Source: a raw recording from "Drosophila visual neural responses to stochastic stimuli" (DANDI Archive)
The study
The authors altered ion channel expression in single cell types of the fruit fly motion-detection circuit, to ask how the timing of excitatory and inhibitory inputs sets the speed tuning of the direction-selective T4 (light edges) and T5 (dark edges) neurons. Mi1 is one of the excitatory inputs to T4.

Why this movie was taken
It is one of many recordings comparing manipulated flies with controls. By its label, this living female is a genetic control: Mi1 driver, no manipulation. Two-photon imaging (930 nm) of T4 and T5 in the optic lobe with GCaMP6f, brighter as calcium rises. Left: fluorescence. Right: dF/F against each pixel's 25th percentile in the clip (black -100%, white +1476%). Clip 0 to 59.69 s, 195 frames, each averaging 4 raw frames (about 0.31 s; the 13 Hz rate is taken from the file, whose header also says 3 Hz). It is the start of a longer recording (raw frames 1-780 of 12762). The session included isolated bars, but stimulus and timing here are not stored. Frames appear already motion-corrected; 609 of the 780 were moved back from large shifts, so black margins, jumps and false changes near edges are possible. Stripes or uniform flicker are probably stray stimulus light. No scale; orientation uncertain.

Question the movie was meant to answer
How do T4 and T5 calcium signals behave during visual stimulation in a fly with unmanipulated Mi1, for comparison with altered flies?

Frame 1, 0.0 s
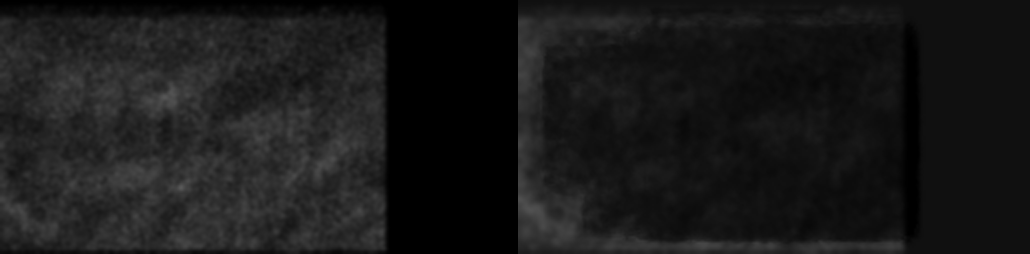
The tissue is the optic lobe of a living fly, where T4 and T5 neurons turn local changes in light into direction signals. From other work, T4 dendrites in the medulla combine fast excitation from Mi1 and Tm3 with input from Mi9, Mi4, C3 and CT1 at neighbouring points in visual space. T5 dendrites in the lobula make a similar comparison for dark edges, using Tm cells and CT1. The relative timing of these inputs favours one direction and a range of speeds, and T4 and T5 axons sort into four lobula plate layers by preferred direction. Because Mi1 is unmanipulated here, this fly should show the normal timing against which altered flies are judged.

At this moment T4 and T5 appear to be near resting calcium. GCaMP6f gives a dim, grainy signal with faint broad patches, probably packed neurites whose individual terminals cannot be resolved, and dF/F across the interior stays close to zero. No group of cells stands out as strongly active. The raised dF/F along the borders follows the shifted frame edges, so it cannot be read as calcium entry. Quiet cells would fit a blank or non-preferred stimulus, but the stimulus is unknown and one frame cannot separate these.

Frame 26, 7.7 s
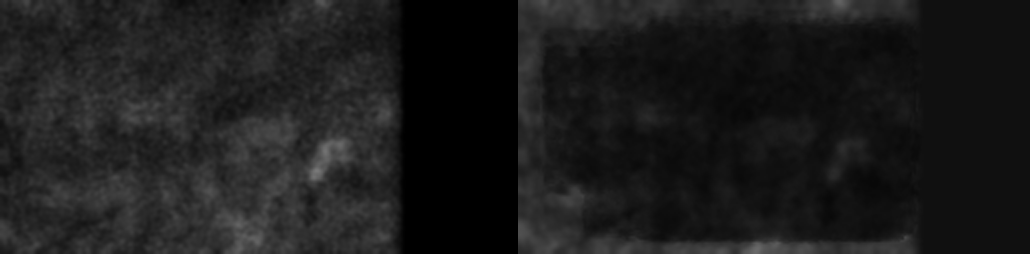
Most T4 and T5 neurites remain near baseline calcium, but one small group is probably becoming active. A short, hooked GCaMP6f structure stands out from its dim surroundings at 7.7 s, about 1.6 times as bright as over the preceding 0.6 s, when the tissue was aligned but this spot was still dark. The same place was faintly bright at 0.3 and 0.6 s, so these neurites may have responded once before.

If this is calcium entry, a moving edge probably reached the receptive fields of a few neighbouring cells in their preferred direction, so that excitation arrived before inhibition could cancel it. The response would then stay local because each T4 or T5 cell samples only a few adjacent columns. The other possibility is that the brain moved in depth and brought a brighter neurite into focus, which sideways alignment cannot correct. One appearance cannot decide between them.

Elsewhere, patches in the lower neuropil brighten slowly to about 1.7 times their starting level by 3 s and sink back by 6.5 s. The tissue stays nearly in place meanwhile, so sideways shift does not explain this. Weak activity spread over many neurites, or a slow drift in depth, could.

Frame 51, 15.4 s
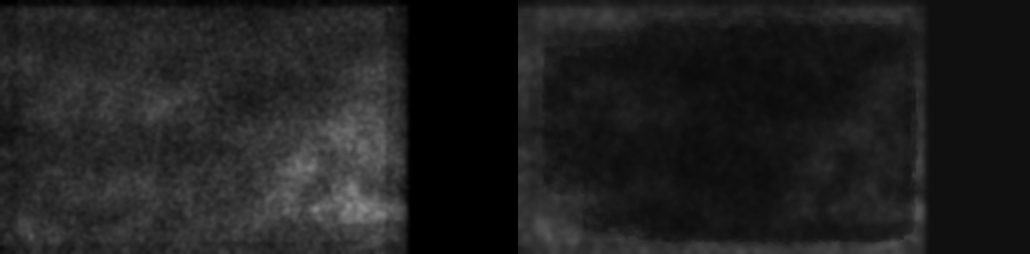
An ordered wave of calcium crosses the T4 and T5 neurites, after a first local response. The hooked structure fills into a compact C shape, brightest between 8.3 and 8.9 s, and has lost more than half its rise by 10.2 s, while two groups farther across the neuropil brighten. The patch beside it changes little, which favours calcium over a focus shift.

At 11.7 s intensely bright groups then enter at the corner opposite the hooked structure. The active front moves along the lower rim through 12.0 and 12.3 s, passes below the middle at 12.6 and 12.9 s, and reaches the hooked structure's side by 13.5 s. An upper group brightens alongside at 12.0 to 12.6 s without leaving its place. The groups behind dim as those ahead light up, and the tissue itself stays aligned, so this is not one bright object sliding across the field. The dF/F at the border is unreliable, but the raw brightening continues well into the interior.

Such a sequence over about 2 s would fit a bar or edge crossing neighbouring columns in retinotopic order, each group falling silent as excitation ends, inhibition takes over and calcium is cleared. Speed and direction in visual space remain unknown, because the stimulus is not stored. By 15.4 s only a diffuse glow remains where the wave ended.

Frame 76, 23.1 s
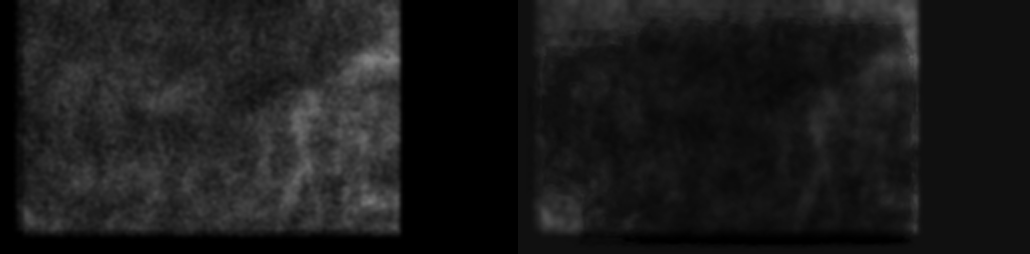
T4 and T5 neurites on the side where the wave ended return to rest over several seconds and then become active again, probably as new stimuli enter their receptive fields. The diffuse glow shrinks to a small patch by 16.6 s, then short streaks of GCaMP6f signal brighten at about 17.5 s, weaken by 19.1 s and are gone at 20.6 s. Between 21.5 and 22.5 s a longer, thin process with a bend rises there and is still distinct at 23.1 s, probably a neurite or a bundle of them filling with calcium along its length.

A dim patch in the middle of the neuropil stays visible throughout, including when the streaks vanish. This favours calcium clearing over a general loss of focus, although tilt or movement in depth could still swap which neurites are in view, so the streaks and the longer process need not be the same cells.

A group at the border brightens with the bent process and about doubles between 21.2 and 21.8 s. Its place was already in view and dim, so this is probably a real and fairly sustained response, although its dF/F is unreliable there.

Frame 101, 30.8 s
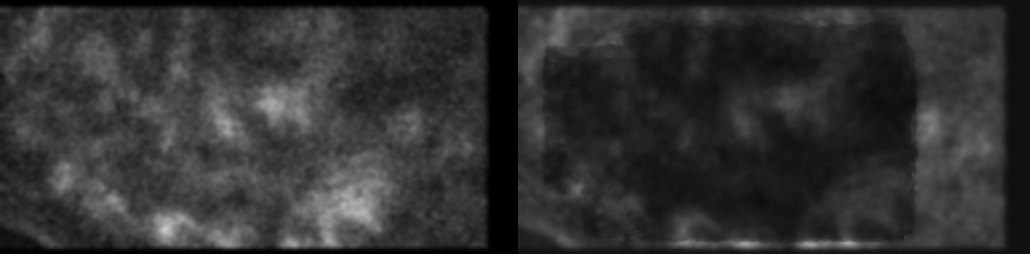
A second ordered wave of calcium crosses the T4 and T5 neurites, following the same direction as the one at 11.7 s. Bright groups appear at the same lower corner by 24.0 s, the front runs along the lower rim through 24.3 and 24.6 s, and it reaches the far side by 25.2 to 25.5 s. The bent process is the last part of this path. Its outline is already visible at 23.1 s, it roughly doubles to a peak at 25.5 s just after the rim neurites below it, and it falls back by 27.1 s. The tissue stays aligned meanwhile, so the order belongs to the neurites, although movement in depth may exaggerate the fall. GCaMP6f decay alone would be fast enough. The border group that rose at 21.8 s also clears by about 27.5 s.

A repeat 12.3 s later, through largely the same neurites, makes a recurring bar or edge more likely than spontaneous activity.

From 28.6 s other groups brighten with no single front: first one near the border where the wave began, then a forked group in the middle that peaks at 29.5 s, then the lower rim and a broad patch beside it, both bright at 30.8 s. The field of view shifts between 30.2 and 30.8 s, but the central pair and rim groups keep their spacing across it, so they are the same neuropil.

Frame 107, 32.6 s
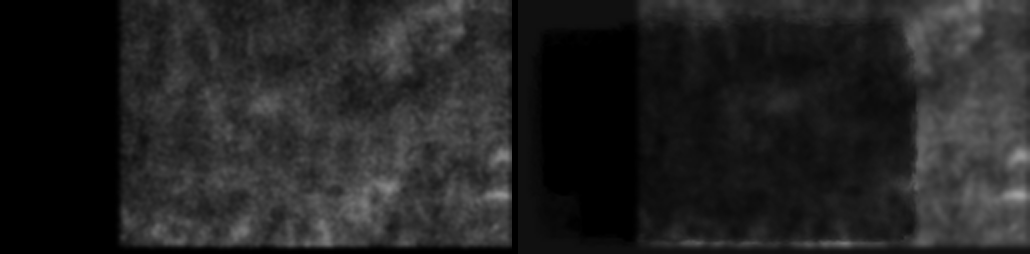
Different T4 and T5 neurite groups dim at different times, which is more than one uniform loss of focus would produce. The paired central patches weaken within about 0.6 s, while one rim group peaks at 31.1 s and the broad patch beside the rim stays bright until 32.0 s. As the centre fades, two thin strands join into a hairpin at the upper edge of the neuropil at 31.4 to 31.7 s, with a modest dF/F rise.

This staggering would fit local calcium signals, with inputs to some columns ending as others begin. However, a tilting brain could also carry neurites through the focal plane one after another, and the hairpin's short life cannot separate these.

The general dimming from 32.0 s coincides with blur and a large shift, so it is not evidence of silencing. A faint central patch is visible again at 32.6 s, probably resting GCaMP6f in the same neuropil. The bright streaks at the far border may be tissue newly brought into view, so I would not call them a response.

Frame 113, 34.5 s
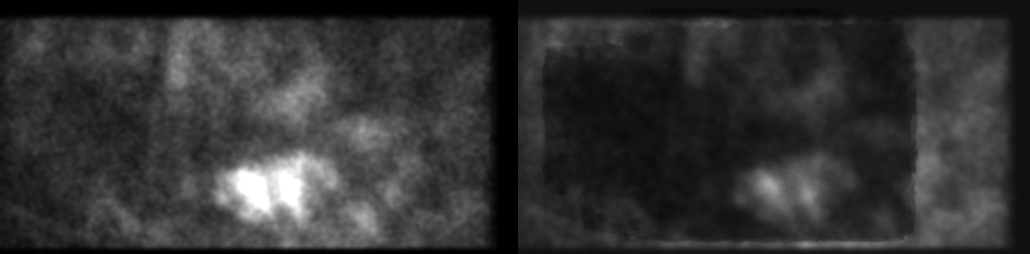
A new wave of calcium crosses the T4 and T5 neurites, this time in the opposite direction to those that began at 11.7 and 24.0 s. The neuropil is dim until 33.2 s. Groups near the far border, where the earlier waves ended, brighten at 33.5 s, a neighbouring lobe deeper in the field lights up at 33.8 s, the next at 34.2 s, and two large lobes one step further are intensely bright by 34.5 s. The groups behind the front fade while two flanking patches hold their positions, so this is not simply one bright object sliding across the field. The interior dF/F rises too, away from the unreliable borders.

Such a reversal would fit a bar or edge now moving the other way across the same strip of columns, whose retinotopic order T4 and T5 neurites preserve. Speed and direction in visual space remain unknown. One lobe nearly vanishes within 0.3 s, fast even for GCaMP6f, so tilt or movement in depth may have contributed.

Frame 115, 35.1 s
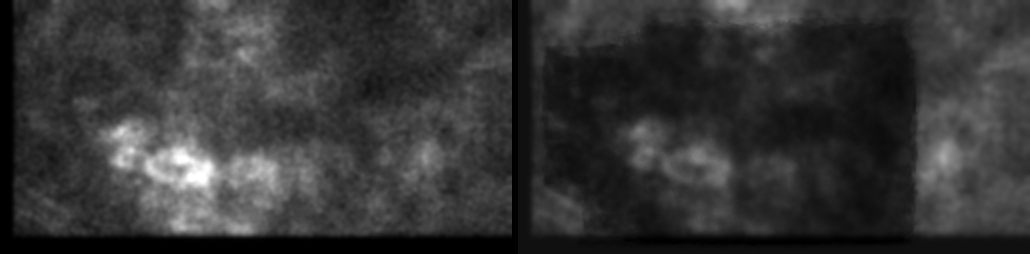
The wave of calcium continues through the T4 and T5 neurites in the same direction, which strengthens the case for a stimulus crossing neighbouring columns in order. By 34.8 s the two intense lobes have given way to a row of active groups reaching further ahead. By 35.1 s the brightest signal lies in a ring-like group and a smaller cluster beyond it, while dF/F falls behind them. The fainter patches above stay nearly in place, so this is not just the whole brain sliding.

The groups behind fade in order to a weak glow rather than vanishing, as expected if excitation ends, inhibition follows and GCaMP6f releases its calcium over several tenths of a second. The ring is probably several neurites around a less active or unlabelled core. The peak stays about as strong as at 34.5 s while the front advances, so the response is being handed on rather than dying out. The lobes also change shape as the frame shifts, so movement in depth may still alter which neurites are in view.

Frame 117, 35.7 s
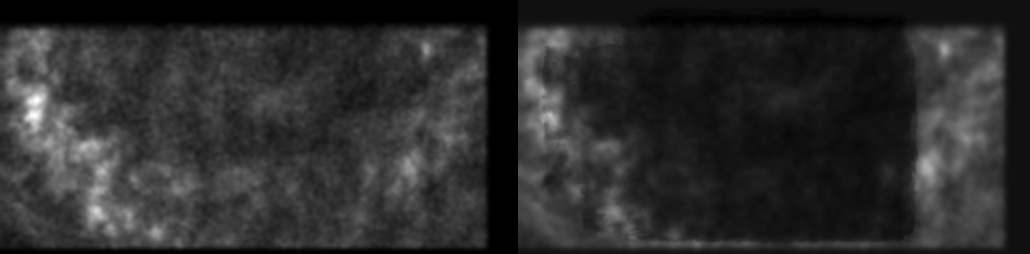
The wave of calcium moves on through the T4 and T5 neurites, and the groups it leaves behind now show their decline clearly. The ring-like group keeps its outline as it dims at 35.4 s and is only faint by 35.7 s, and the group behind it fades in the same way. The ring barely moves between those two frames, so falling calcium explains the loss better than a swap of neurites, and weakens the movement-in-depth explanation for this step.

Ahead of the ring, a curved chain of neurites reaching to the lower rim is brightest at 35.4 s and partly dimmer by 35.7 s, while a group further along brightens. The chain lies across the path, perhaps because those neurites view the same strip of visual space. This order still fits an edge or bar crossing successive columns, with excitation ending behind it. The newest active group lies near the frame border, so its raw brightening is more trustworthy than its dF/F.

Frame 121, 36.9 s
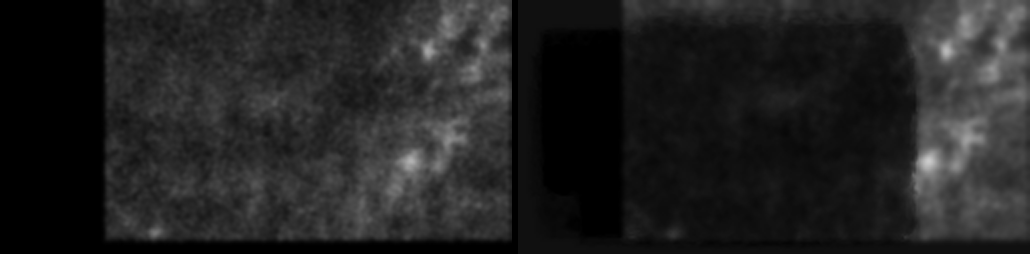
The wave of calcium reaches the last T4 and T5 neurites in view, then passes out of sight. The curved chain falls to a weak glow by 36.0 s. That frame is blurred, but the chain is still dim at 36.3 s when fine detail is sharp again and the central patch is in place, so its calcium has most likely fallen. Just beyond it, one compact group is already the brightest signal at 36.0 s and remains so at 36.3 s, continuing from the bright pair seen at 35.7 s. These are probably the next neurites along the path, although movement in depth could also change which ones are seen.

Its disappearance by 36.9 s is not silencing, because a large shift has carried that tissue out of the frame. On the opposite side, where the wave began, several groups look brighter at 36.9 s. The shift reveals some of them, and the others were already visible and vary with sharpness, so a new response is possible but not shown.

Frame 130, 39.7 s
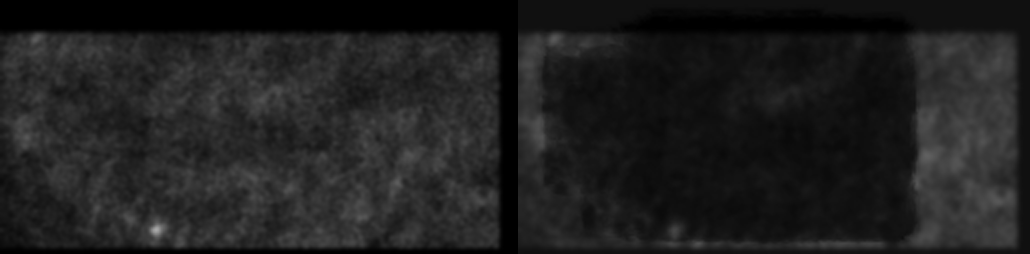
The T4 and T5 neurites where the wave began become active again, then return toward rest. The groups I could not judge at 36.9 s stay in almost the same frame position until 38.8 s. Within the lower cluster, brightness passes from one knot to its neighbour by 37.5 s, where it peaks at about 1.4 times its level at 36 s, then sinks to well below that level by 38.8 s. The upper group weakens over the same period. This makes a second local response about 3.5 s after the wave began more likely, perhaps a new stimulus reaching the same columns, with excitation then ending and calcium being cleared.

The central patch gives its own brief response as those groups fade. It rises about 1.6-fold at 38.5 s and has lost most of the rise by 39.1 s, and a spot on the lower rim brightens from about the same time. A uniform loss of focus is therefore not the cause of the fading, although tilt could still contribute, and the central patch is not purely a resting landmark.

The large shift at 39.1 to 39.4 s keeps this region in view, still dim, and reveals only a faint patch where the wave left view, probably resting or residual GCaMP6f signal. No new wave follows by 39.7 s.

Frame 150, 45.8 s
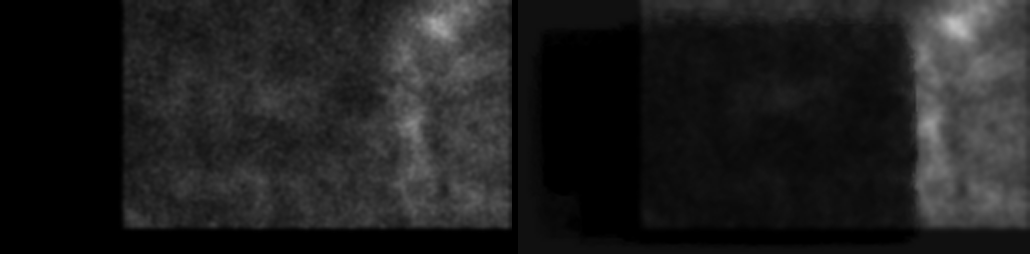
After several quiet seconds, T4 and T5 neurites on the side where the last wave began become active again. From 40.6 to 43.7 s nearly all the neuropil stays near resting calcium. The exception is a compact spot on the lower rim, which holds its brightness until about 41.5 s and then sinks gradually, still faintly visible at 44.3 s. That is too slow for GCaMP6f decay alone, so its calcium is probably sustained, or it is a steadily bright structure drifting out of focus.

The shift by 44.9 s brings more of the starting side into view, still dim. By 45.8 s, with the frame in nearly the same position, a curved band of neurites has doubled in brightness and a group at its upper end has tripled. The shift alone therefore does not explain them, and the central patch barely changes, which argues against general brightening. Movement in depth could still contribute.

A stimulus reaching those columns would fit, but no ordered spread is visible yet. The raw rise is better evidence than dF/F, which is unreliable there.

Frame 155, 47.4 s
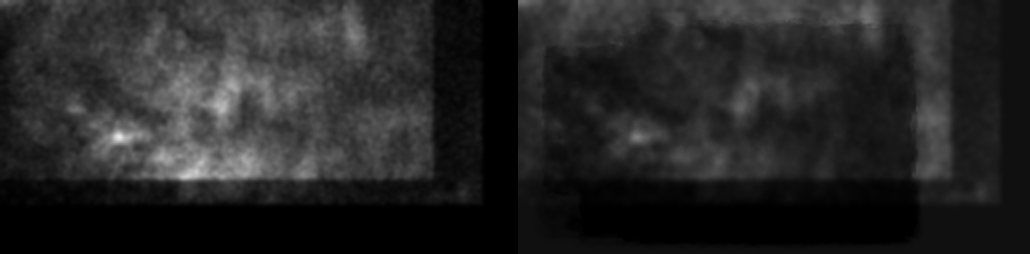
Another wave of calcium now crosses the T4 and T5 neurites, in the same direction as the one at 33.5 s and opposite to those at 11.7 and 24.0 s, so the band I could not interpret at 45.8 s was probably its start. By 46.5 s, with the frame back where it was, the active front has moved from that band into groups nearer the centre. The hooked shape at 46.2 s is less reliable, because that frame blends shifted images. Lower groups further along peak at 46.8 to 47.1 s, and a compact knot beyond them stands out at 47.4 s. A thin upper strand stays nearly in place from 46.5 s despite later shifts, so whole-brain sliding cannot explain the progression.

The repeat 12.3 s after the previous wave, the same interval that separated the two waves in the other direction, strengthens the case for a timed edge or bar crossing columns in order. An upper group advances alongside the lower one, perhaps neurites in another layer viewing the same strip. A diffuse glow lingers behind, as expected while GCaMP6f calcium clears, though defocus may contribute.

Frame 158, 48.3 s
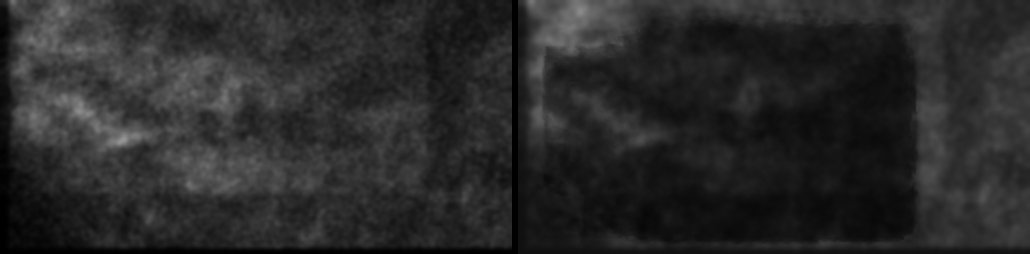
The wave of calcium reaches neurites near the end of its visible path, which then begin to recover. By 47.7 s a chain of T4 and T5 neurites extending onward from the compact knot is intensely bright, although only a faint spot marked its place 0.3 s earlier. The knot stays almost where it was, so sideways movement cannot account for the new signal. The chain brightens within one averaged frame, but the front now covers about that distance in 0.3 s, so its order is probably just too fast to resolve here.

Behind it, the lower and central groups have weakened. The chain keeps its outline as it loses about half its brightness by 48.3 s, and the central patch remains visible, which favours calcium clearing after excitation ends, although blur exaggerates the fall at 48.0 s. A diffuse region above the chain also brightens from 47.7 s, perhaps the upper group's continuation, but its high dF/F lies at the unreliable border.

This wave and the one at 33.5 s light largely the same neurites, in a band inside the lower rim, whereas the two opposite waves ran along the rim itself. That is what opposed direction preferences in separate T4 and T5 subtypes would produce.

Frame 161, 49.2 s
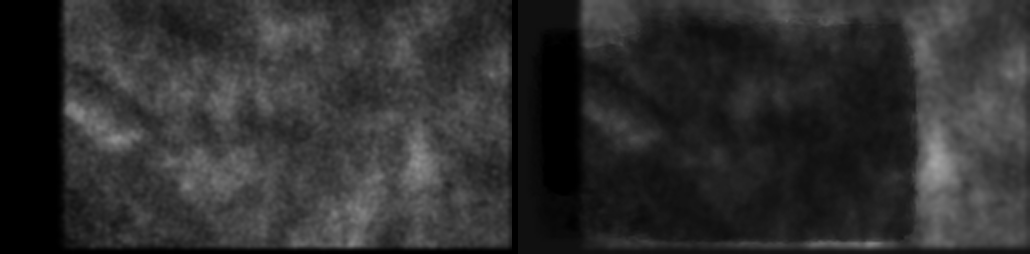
The T4 and T5 neurites where the latest wave began become active again, while those at its far end keep a residual calcium signal. A spindle-shaped group and a diffuse band below it stand out on the starting side by 49.2 s, after a thin, partial streak at 48.9 s. Their positions were already at least partly in view and dim at 48.3 and 48.6 s, so the large shift alone does not readily explain them. Movement in depth could, and the spindle's high dF/F lies in the unreliable border.

This comes about 3.4 s after the wave appeared at 45.8 s, close to the delay before the local response at 36.9 s. The repeat makes a stimulus-linked sequence more likely, perhaps a bar's trailing edge or a new stimulus reaching the same columns.

At the far end, the chain's rapid fall has stopped, and it stays in place at a steady level of about half its peak from 48.3 to 49.2 s. Some calcium therefore outlasts the main response, through weak continued excitation or slow extrusion. The shift cuts off its outer end, and that loss is not silencing.

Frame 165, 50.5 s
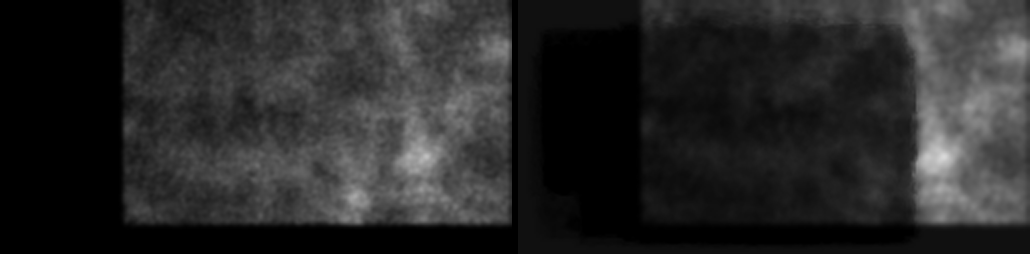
The T4 and T5 neurites on the side where the latest wave began stay active and strengthen, but no new wave crosses the neuropil. The spindle-shaped group holds its place from 49.2 s and is about a quarter brighter at 50.2 s than at 49.5 s, two similarly sharp frames, so focus alone does not easily explain the rise. The band below it resolves into a narrow streak of active neurites reaching the lower rim, and another group nearer the outer border brightens.

The waves at 33.5 and 45.8 s had moved well inward by this stage. This response remains local, like the one at 37.5 s, perhaps because the stimulus covers only those columns or drives their neighbours too weakly. Movement in depth could still contribute.

At the far end, the chain dims only modestly by 50.2 s, consistent with residual calcium clearing slowly. Its absence at 50.5 s is not silencing, because the shift carries it out of view.

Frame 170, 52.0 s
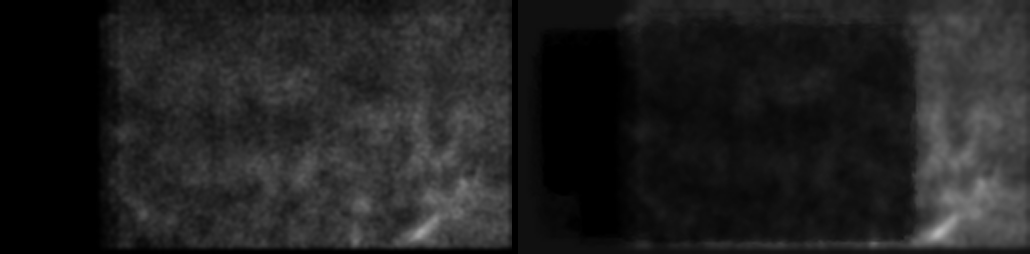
The T4 and T5 neurites on the side where the last two waves began now return toward resting calcium, ending the local response without a new wave. A forked group of neurites, sharpest at 50.8 s, keeps its outline and roughly its place as it weakens through 51.1 and 51.4 s, and is barely visible by 51.7 s. A small group near the lower rim dims over the same period.

Excitation has probably ended, and a loss over roughly a second fits calcium extrusion and GCaMP6f decay. The kept outline favours clearing over a swap of neurites, but the rest of the neuropil also dims somewhat by 51.7 s, so defocus or movement in depth probably exaggerates the fall. The sharpening at 50.8 s is better focus, not new activity.

The bright streak at the lower border at 52.0 s lies mostly in tissue that the shift has just brought into view. Those neurites may be active, but when their calcium rose is unknown.

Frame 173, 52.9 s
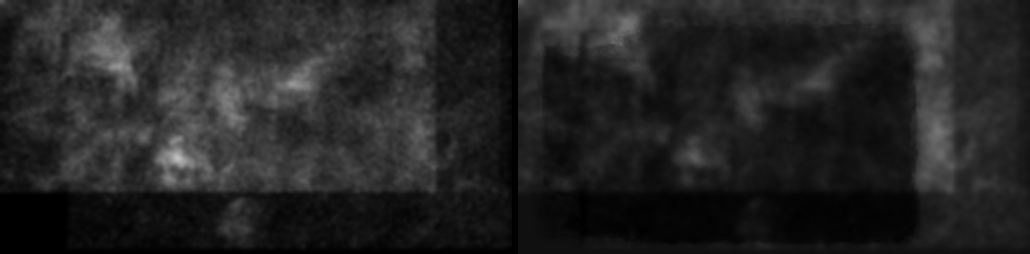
Several separate groups of T4 and T5 neurites become active within about 0.6 s, including the middle of the neuropil. A forked central group and a knot on the lower rim emerge by 52.3 s and are strongly bright by 52.6 s, when a third group lights up beside them. The frame position hardly changes during this rise, so sideways shift cannot explain it. Meanwhile the lower-border streak, probably active at 52.0 s, fades, which argues against uniform refocusing, although tilt remains possible.

The nearest precedent is the forked central group of 29.5 s, which lay in nearly the same place and also rose together with other groups. Near-simultaneous starts would fit a bar lying across several columns, neurites in different layers viewing the same strip, or activity that no moving edge drives. No single ordered front is evident, so I would not call this a wave.

At 52.9 s the third group and one arm of the fork brighten further as the fork's stem weakens, perhaps as excitation moves on. That frame blends different positions, however, and the rim knot's loss is not silencing because its region received fewer averaged frames.

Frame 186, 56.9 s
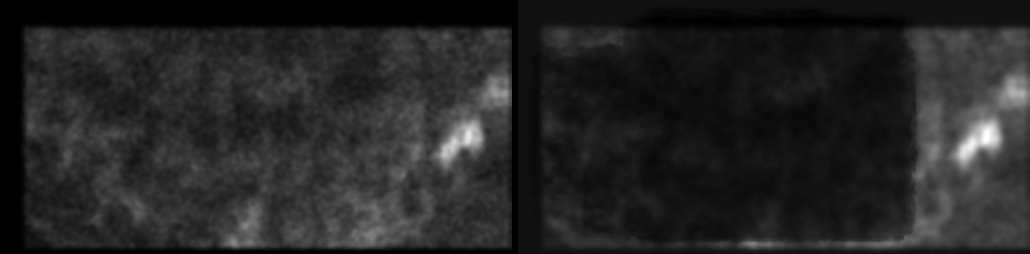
The T4 and T5 neurites active at 52.9 s clear much of their calcium, while others respond briefly. The central fork is already weak by 53.5 s. Looped neurites on the lower rim are bright by 53.8 s and a chain of small spots to one side by 54.2 s. Both weaken in nearly the same place by 54.8 s and approach rest by 55.7 s, apart from two small groups that brighten slightly at 55.4 s. Softer focus probably exaggerates the fall. The activity has no clear single direction, so it still does not look like a wave.

By 56.9 s, a compact group and a smaller patch beyond it become intensely active near one border. Their position was in view and dim at 56.3 s, so the shift alone does not explain them. The group has the place and outline of the hooked structure that responded at 7.7 to 9.5 s, so the same neurites are probably active again about 49 s later, together with the same fainter neighbour. A chance movement in depth is unlikely to bring back the same shape at the same place, so a stimulus returning to those columns is the better reading. The raw rise is more trustworthy than dF/F there.

